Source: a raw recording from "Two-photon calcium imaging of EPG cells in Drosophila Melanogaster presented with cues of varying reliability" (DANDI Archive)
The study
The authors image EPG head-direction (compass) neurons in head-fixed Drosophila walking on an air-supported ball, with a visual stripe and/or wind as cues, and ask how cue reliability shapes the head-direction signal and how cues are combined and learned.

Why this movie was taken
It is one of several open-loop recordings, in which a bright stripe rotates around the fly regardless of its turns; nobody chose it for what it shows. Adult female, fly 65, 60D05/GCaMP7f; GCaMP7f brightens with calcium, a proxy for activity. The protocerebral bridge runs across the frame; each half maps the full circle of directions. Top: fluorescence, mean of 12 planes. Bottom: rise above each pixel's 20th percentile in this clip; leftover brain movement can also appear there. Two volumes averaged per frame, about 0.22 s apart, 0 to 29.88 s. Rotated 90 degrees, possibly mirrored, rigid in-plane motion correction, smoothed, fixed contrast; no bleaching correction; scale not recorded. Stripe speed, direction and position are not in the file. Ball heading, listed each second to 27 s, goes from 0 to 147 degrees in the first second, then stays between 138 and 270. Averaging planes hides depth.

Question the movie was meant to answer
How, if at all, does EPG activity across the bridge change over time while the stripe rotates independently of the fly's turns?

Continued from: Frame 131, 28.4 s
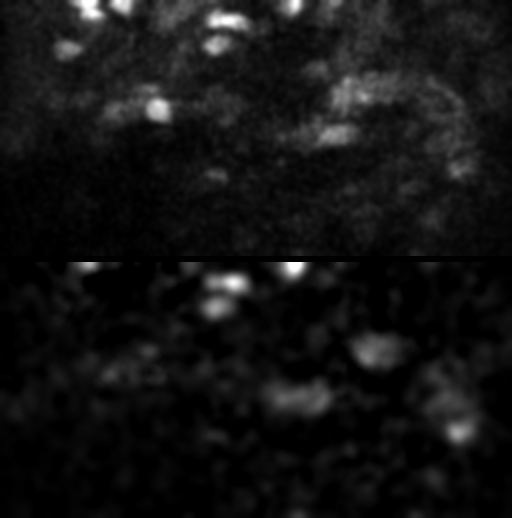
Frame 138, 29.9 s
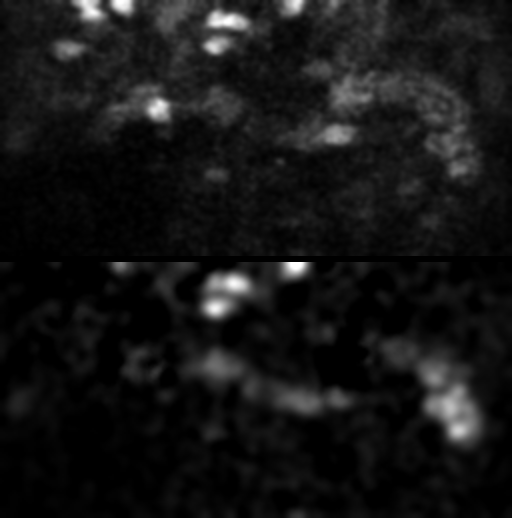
The EPG bump broadens across most of the compass map, then narrows at the lateral side of the long-arch half: the clearest sign yet of rotation rather than alternation between two sites. By 28.6 s GCaMP7f fills the arch from inner part to lateral end, and the other half's outer patch rises. The inner arch peaks around 29.2 s, then fades, leaving the outer arch and lateral end dominant by 29.7 s. As the lateral end was active first and its rise had already spread up the outer arch, the simplest path is onward across the seam, from medial end to lateral end to outer arch. Outward travel from the inner arch remains possible.

Meanwhile, the other half loses its outer patch as a rise strengthens nearer the midline, the partner that a repeated map predicts for a bump at the opposite lateral end. The returning medial rise again fits wrap-around, and the medial probable cell bodies brighten. The simultaneous breadth at 29 s could be fast movement blurred by slow GCaMP7f decay, or weak inhibition that lets several directions stay active, and depth movement may add to it. Heading was last listed at 27 s, at its highest value, and the stripe's position is unknown, so the cue cannot be identified here.

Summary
EPG compass neurons sustain one bump of activity, which the bridge should repeat in each half (PMC5440168, PMC9477501). In other work, recurrent excitation and broad inhibition maintain it while turning and visual inputs move it. Here GCaMP7f mainly alternates between two positions. One is the inner arch of the long-arch half, with a partner patch in the other half (5.0, 22.2 s). The other is the seam of the map, with activity at that half's medial end and sometimes its lateral end (1.5, 8.1, 24.2 s). The bump returns to the inner arch near 4, 9.4 and 20.7 s and briefly near 26.4 s; near 14.6 s it rebuilds there after an incomplete departure. Within arch visits both halves sometimes shift together, away from the seam (12.4 to 13.1, 17.0 to 18.3, 22.7 s). From 27 s the lateral end strengthens, activity broadens from 28.6 s, and by 29.9 s the outer arch and lateral end dominate, with a rise near the midline in the other half. The opening frame's extra patches also open the same fly's other recording, so they are probably a start-up artefact.

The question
EPG activity clearly changes over time, and its changes go with the fly's own turning better than with a steadily rotating stripe. From 4 to 27 s the bump sits on the inner arch when ball heading is lower and at the seam when it is higher (about 205 to 270 degrees, at 7 to 9, 20 and 24 to 26 s); the arch-versus-seam balance and heading correlate at r = -0.73, a closer match than in any time-shifted comparison. The same fly's other open-loop recording shows the same relation, but another fly's does not. The match is imperfect: the bump's offset from heading drifts in the first 5 s, and the returns near 14.6 and 26.4 s lack a matching listed turn. In a third fly the bump cycles through its bridge about every 3.8 s, even while the fly stands still, so stripe following can be seen when it occurs. Here there is no such regular cycle: alternations at roughly 5 to 6 s lose their regularity, and the outer arch is seldom active before 28 s. The stripe could still contribute, directly or by making the fly turn; without its position, this movie cannot exclude that.

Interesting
1. Activity usually weakens before relocating, and two sites can coexist (20.3 s); at 14.0 s the old site recovers. This could mean that a weak bump suppresses rivals poorly. Confidence is moderate, because GCaMP7f decay creates overlap and the medial site is never as bright as the arch. Test by relating bump strength to later jumps, with faster imaging and aligned stripe and turning records.

2. Outer cell bodies follow the inner arch, and the medial group follows the lateral end at the seam (22.2, 29.9 s), each about 0.4 to 0.7 s later. They may belong to EPG neurons serving those directions. Confidence is moderate for the pairing and the lag, which could be slower calcium in the soma. Test by single-cell labelling or photoactivation, and cross-correlation within planes.

3. The partner patch is clear with the inner arch, but the other half rarely shows one at the seam until the end. The likeliest reason is that this half's lateral end, where the partner should lie, is nearly dark in this view; in another fly with both ends visible, the seam partner appears there. Confidence is moderate. Test with glomerulus-by-glomerulus analysis of separate planes and a calcium-independent reference label.

